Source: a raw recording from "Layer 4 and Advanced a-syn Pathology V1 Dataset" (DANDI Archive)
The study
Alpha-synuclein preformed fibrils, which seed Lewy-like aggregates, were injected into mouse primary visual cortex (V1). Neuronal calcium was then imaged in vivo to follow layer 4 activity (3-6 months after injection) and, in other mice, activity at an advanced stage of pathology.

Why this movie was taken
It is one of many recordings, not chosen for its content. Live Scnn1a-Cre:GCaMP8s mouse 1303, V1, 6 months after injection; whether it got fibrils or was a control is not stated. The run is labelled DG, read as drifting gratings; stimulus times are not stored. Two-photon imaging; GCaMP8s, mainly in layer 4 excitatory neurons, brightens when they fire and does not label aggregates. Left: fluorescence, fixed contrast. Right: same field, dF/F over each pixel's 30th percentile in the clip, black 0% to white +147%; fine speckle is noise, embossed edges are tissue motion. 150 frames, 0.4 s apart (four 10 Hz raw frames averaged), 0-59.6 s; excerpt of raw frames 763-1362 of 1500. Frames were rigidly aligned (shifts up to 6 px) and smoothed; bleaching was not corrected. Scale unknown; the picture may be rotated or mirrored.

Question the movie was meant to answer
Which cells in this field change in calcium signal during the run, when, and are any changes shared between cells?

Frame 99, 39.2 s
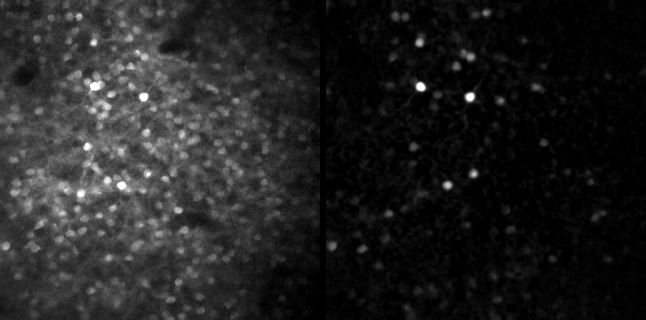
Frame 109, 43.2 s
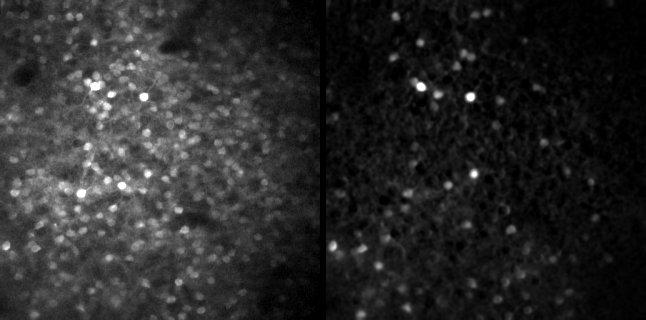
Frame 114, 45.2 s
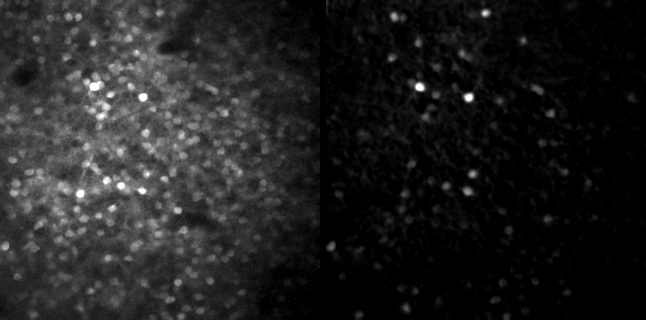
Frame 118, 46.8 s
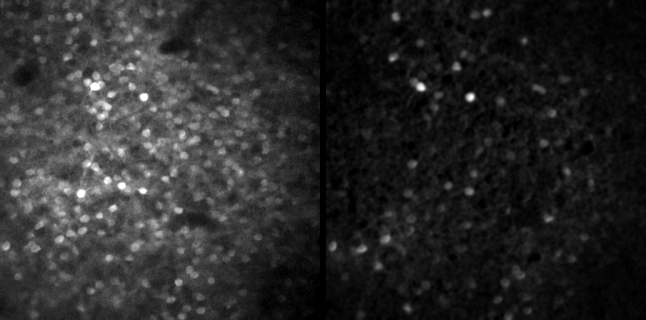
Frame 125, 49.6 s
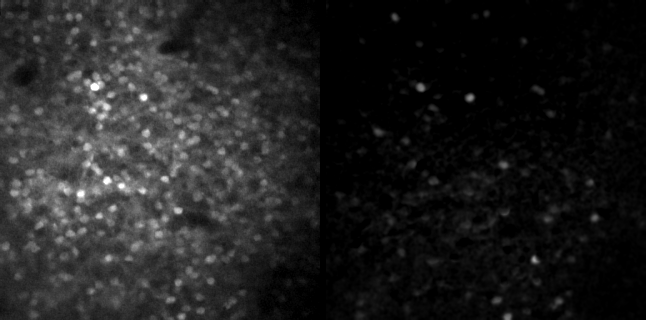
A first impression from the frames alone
The final ensemble partly repeats the one seen about 20 s earlier. Frames: the soma below the mid-field row that is very bright at 59.6 s lies where one of the two mid-field neighbours was active at 38.8-45 s. At least two weaker somata, plus both dominant cells and the elongated profile, also appear at matching positions in the 38.4-40.8 s and 59.6 s frames. The onsets, near 38.8 and 58.8 s, are about 20 s apart, or five of the roughly 4 s cycles. The notes treat the final group as new and do not compare membership. Inference: a returning grating direction or a recurring internal ensemble could do this. Several members were active often, and other cells do not repeat at 20 s, so chance is a serious alternative.

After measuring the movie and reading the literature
A few V1 cells light up again together
In one visual-cortex recording, 6 of the 27 nerve cells that brightened at the end had also brightened 20 seconds earlier, but other nearby stimulus cycles share just as many cells and much of the match comes from one cell, so there is no good evidence that a particular group or a 20-second rhythm returned.

What cannot be tested comes first. Stimulus directions, behaviour and fibril status are not stored, so whether a grating direction returned cannot be decided here.

What is seen: cells that brightened near frame 97 partly brighten again at frame 147. Both dominant somata, the soma below the row, the elongated profile and one far-side soma match in position. Other apparent matches are different cells. The clearest case is one neuron: the soma below the row is almost silent for 38 s, jumps by about 1.1 dF/F, flickers near frame 110, falls to baseline and jumps by about 1.2 at the end. The dominant cells are weak evidence, because both were already raised in the previous cycle.

Of 223 cells, 6 are shared between the 15 recruited at frame 97 and the 27 at frame 147. Chance gives 5.7 once cell and cycle totals are kept, or 5.3 within the late epoch alone. Three neighbouring cycles share 6, 8 and 7 with the last.

The correlation is less one-sided. Over all cells the pair is 3rd of 105 and 2nd of 28 late pairs, and stays 2nd after the shared late pattern is removed (r=0.38). Permutation and one of four overlap thresholds also favour a repeat. But one soma supplies 39%; without it the pair is 10th of 28, and its maximum-statistic p is 0.34. Cell-centred it is 20th of 105, and in left-panel fluorescence 11th of 28. The test finds known repeats and would see one of half the cells, but would miss a quarter-sized one.

Nothing singles out 20 s: the other two late five-cycle pairs are negative, and 0 of 5 other movies peak at that lag. In the same-field spontaneous run the shared cells are somewhat correlated (p=0.017), but so is an unrelated set (p=0.003), and the key soma stays quiet.

Averaging and excerpting cannot copy a pattern across 20 s, though the clip ends four frames into the last response.

Best account, by inference: late cycles draw on overlapping cells in a more active epoch, with one or a few neurons responding twice. Variable grating responses and state-dependent similarity in mouse V1 are known (PMC5955581; PMC9481246). Nothing new is established. No source paper was found.

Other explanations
1. Same or similar grating direction returned and recruited a few tuned cells (about 30%). For: soma (185,121) steps up at 2 onsets and never in the spontaneous clip; partial r 0.38. Against: it also rises near frame 110; 21 of 27 last-cycle cells were not up at 97. Not testable without stimulus times.
2. Recurring internal ensemble (about 5%). For: the 6 shared cells are more correlated than activity-matched sets in the spontaneous run (0.31 against 0.03, p=0.017). Against: 3 of 5 sets tested reach p<0.05 there, including the unrelated frame-128 set (p=0.003); the best spontaneous frame matches the cycle vectors at only 0.27 and 0.38; the key soma is quiet.
3. Fixed five-cycle sequence (about 1%). Against: 2 of 3 late lag-5 pairs are negative, 0 of 5 other movies peak. In its favour but weak: three early lag-5 pairs are 0.25-0.30, yet lags 1-4 average higher (0.12-0.16 against 0.10).
4. Processing or motion artefact (about 2%). Four-frame averaging and excerpting cannot copy a pattern across 20 s, but the clip stops four frames after the last onset, so its decay is unseen. The shared baseline and dF/F cap could inflate similarity; only 2 of 223 cells reach the cap, and left-panel data agree on a modest similarity, though soma (185,121) is among its saturated cells. Residual block motion is about 0.5 px.

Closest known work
Nearest: PMC5955581 (opened), mouse V1 layer 2/3, 12 grating directions in pseudo-random order: single-trial responses highly variable even in tuned cells, with coordinated increases during gratings and running. Same: partial, variable recruitment. Different: layer, known stimulus times, no fibrils. Left as new: nothing established here. Others opened: PMC9481246, V1 population similarity between repeats depends on behavioural state; electrophysiology. PMC8376248, layer 2/3 V1 ensembles recurring in evoked and spontaneous activity, with Jaccard similarity and shuffles. PMC8643497, striatal fibrils, layer 2/3 somatosensory cortex, more activity and synchrony; no gratings or V1. PMC6971207, Scnn1a layer 4 V1 responses to familiar gratings.

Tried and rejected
Optical-flow registration gave no output; replaced by block phase correlation. Left-panel traces were dropped for the brightest cells because of display saturation and used only as a check (17 cells excluded). The first similarity run omitted the last onset; redone. The permutation p of about 0.001 was not taken as decisive because it ignores cycle adjacency and the outlier cell; 11 of 28 late pairs pass p<0.05. An earlier draft of this report gave 36 late pairs; the count is 28. It also called the 4 s rhythm clear in three other runs: the spectral peak is 4.0 s there, but lag-10 autocorrelation is only 0.06 here and 0.07 in one of those. The other DG run of this mouse could not be aligned (0.16), so the cells were not checked there.

